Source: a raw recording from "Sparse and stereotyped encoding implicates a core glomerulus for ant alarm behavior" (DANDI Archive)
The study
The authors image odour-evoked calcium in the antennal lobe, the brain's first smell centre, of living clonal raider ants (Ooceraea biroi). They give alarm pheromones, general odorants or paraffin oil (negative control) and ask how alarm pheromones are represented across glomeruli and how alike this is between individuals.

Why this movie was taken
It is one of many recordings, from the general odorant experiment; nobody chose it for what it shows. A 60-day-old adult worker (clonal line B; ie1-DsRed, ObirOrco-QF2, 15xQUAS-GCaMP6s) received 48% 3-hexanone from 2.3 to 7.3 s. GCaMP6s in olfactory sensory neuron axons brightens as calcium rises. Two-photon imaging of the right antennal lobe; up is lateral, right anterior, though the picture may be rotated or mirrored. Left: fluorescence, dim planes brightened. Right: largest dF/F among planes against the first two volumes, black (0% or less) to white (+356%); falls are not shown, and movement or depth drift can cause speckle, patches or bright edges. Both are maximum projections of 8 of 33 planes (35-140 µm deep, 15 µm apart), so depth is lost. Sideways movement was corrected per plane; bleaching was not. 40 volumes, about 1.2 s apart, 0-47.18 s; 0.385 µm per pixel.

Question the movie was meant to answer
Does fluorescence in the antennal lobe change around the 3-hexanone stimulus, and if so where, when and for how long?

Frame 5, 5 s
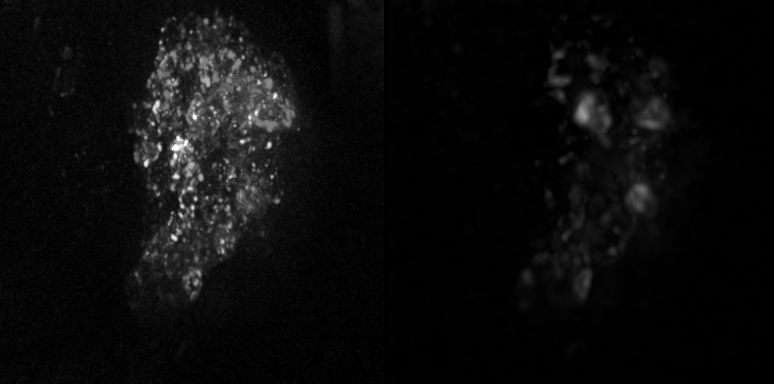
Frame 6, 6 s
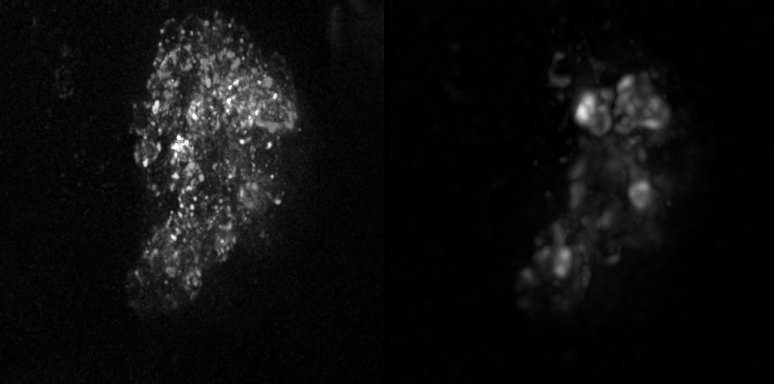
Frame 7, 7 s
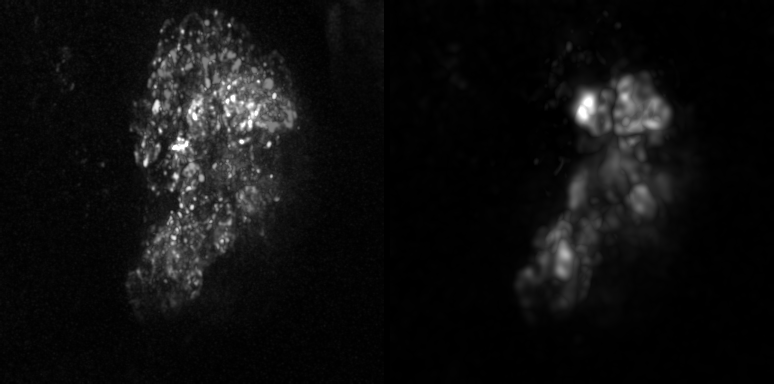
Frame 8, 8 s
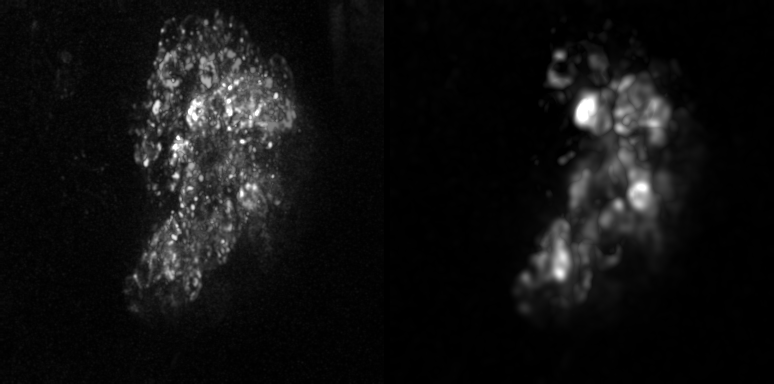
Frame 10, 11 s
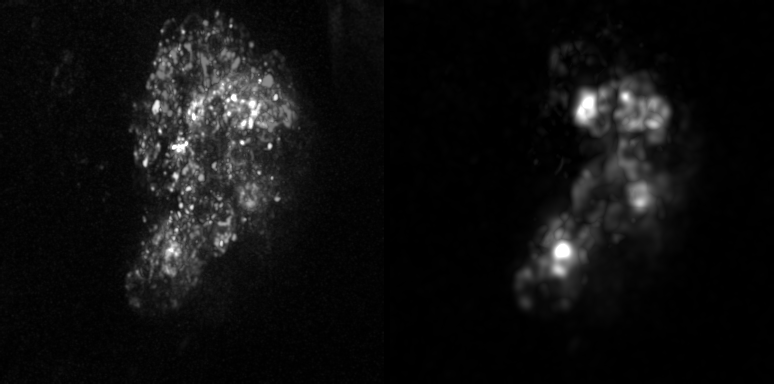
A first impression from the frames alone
The edge glomerulus is first to respond and last to recover. Seen: the edge glomerulus rises first (weakly at 4 s) and is still clearly raised at 45-47 s. The broad-half patch joins at 5 s, climbs faster and higher, then fades to weak by 47 s. Established: a high-affinity receptor responds to lower odour concentrations, both as odour arrives and as a residual tail clears. Inference: one property, high sensitivity to 3-hexanone, could explain both the early onset and the long persistence, without special calcium clearance. The glomerular pattern would then narrow over time toward the most sensitive channel. The lead is only about one volume and depth movement inflates some bright views, but 27 and 45 s have similar outlines and show little decline in the edge site.

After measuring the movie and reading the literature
One ant smell-centre site starts early, fades last
After a 5-second puff of 3-hexanone in one ant, a spot at the edge of the brain's first smell centre begins to brighten one scan (about a second) before the strongest spot and is still glowing 40 seconds later when that spot has mostly faded; a similarly placed spot in a second ant does this more weakly, and the cause is untested.

The deciding tests for the proposed cause, a dilution series, odour measurement at the antenna and single-plane timing, cannot be run on these projected movies. What follows is therefore a timing observation with an untested cause.

The antennal lobe answers 3-hexanone broadly, but its glomeruli do not share one time course. In the main movie the edge glomerulus rises from 12 to 32% at frame 4 while the broad-half patch stays at 3-4%. That rise is the largest of about 150 disc-sized positions, between two volumes of similar depth state, and the zoom shows a new filled disc. The broad patch overtakes at frame 5, so the edge starts first but does not climb fastest.

Movement is the main threat to persistence, since the edge signal swings with depth (r=-0.70). Comparing early and late volumes with matching texture, the edge keeps 82% of its signal and the broad patch 29%. The edge ranks second of 14 sites; the first is a weak site in the motion-speckled upper lobe, and the next keeps 48%. Regressing out motion gives -1.0 against -4.1% per second, and the fluorescence panel agrees, so clipping is not the cause.

Of three other 3-hexanone movies, one from another ant shows a site at nearly the same position with the largest frame-4 rise and the highest matched ratio of 11 sites, but narrowly (0.40 against 0.30), and its regressed slope is not separable. The same-ant repeat is confounded by a depth jump at frame 3: the frame-4 lead nearly ties with another site and the edge ranks only fifth of 19 for persistence, below weaker sites lifted by the jump. The third moved too much to judge.

The projection matters. Planes in a volume are scanned in turn, so a one-volume lead could come from a depth difference, and would recur if the glomerulus lies at similar depth in each ant. It could not make the persistence. Ethylpyrazine in the same ant shows no early lead at the edge, though movement hides the true onset, yet the edge stays raised for tens of seconds, and another glomerulus starts late and does not fade. Early start and long persistence may thus be separate, with slow clearance or sustained firing a serious rival. Sensitivity plus residual odour is my single likeliest account, at about 40%.

The source paper could not be opened. The nearest opened work, in Camponotus, already reports glomeruli with late peaks and prolonged components, and fly receptor axons do the same. This is a new case of a known kind, clear in one movie.

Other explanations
1. Plane timing makes the lead, about 35% (lead only). Planes are scanned in turn at 27.5 per second, so a glomerulus in a later plane can show onset up to a volume earlier. For: the lead is exactly one volume, and similar depth in each ant would reproduce it. Against: cannot make persistence. Not testable after projection.
2. Glomerulus-specific slow calcium clearance or sustained firing, about 35% (persistence only). For: edge also long-lasting with ethylpyrazine. Against: weak at the matching site in the second ant; ethylpyrazine movie moves heavily.
3. Depth movement makes the persistence, about 8% in the main movie, much more plausible in the same-ant repeat. For: r=-0.70 with motion; frame-3 jump in the repeat. Against in main: depth-matched pairs and regression.
4. Motion noise makes the lead, about 15%. For: matched late-frame differences are as large; near-tie in the repeat. Against: the same place ranks first of about 150 in 3 of 3 usable 3-hexanone movies, although the main site was chosen after seeing it.
5. Display clipping, under 5%: worse at the broad patch, left panel agrees.
6. Odour left from earlier trials: not tested; trials are repeated in random order in the related paper.
The percentages for lead and persistence are separate and do not sum to one.

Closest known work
Nearest opened: PMC2841603 (passages), Camponotus ant antennal lobe: time courses differ between glomeruli and odours, some peak late, some have a prolonged tonic component. Same: ant, antennal lobe, aliphatic odours. Differs: projection neurons, 1 s stimulus, seconds rather than tens of seconds. PMC5960692 (opened, passages): Drosophila receptor axons have on, off and prolonged responses by glomerulus and odour; same cell type, different species, no early-onset link seen. PMC11265976 (opened, passages and Methods): same species, indicator, odour and dose; broad 3-hexanone responses, no onset or decay order found. PMC3499765 (opened, passages): receptor type sets speed and sensitivity. PMC4712294 (opened, passages): moth representations lengthen with concentration, but mean latency did not fall until undiluted odour. PMC5684307 (not opened, abstract only): primacy coding. Left as new: only the pairing of earliest start and longest persistence at one clonal raider ant glomerulus, in one clear movie.

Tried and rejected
Raw disc traces were rejected for decay because the edge swings with depth; replaced by depth-matched pairs and motion regression. My first reading that the same-ant repeat confirms persistence was withdrawn after ranking all sites: the edge is fifth of 19 there. rec_15990813 dropped for lasting movement. The matched ranking is uninformative for ethylpyrazine: the top sites all sit near 1, with matches of only r 0.77-0.87. First script failed on a missing module, rerun as; a check output was cut off in rec_15998766, key traces repeated in a check.

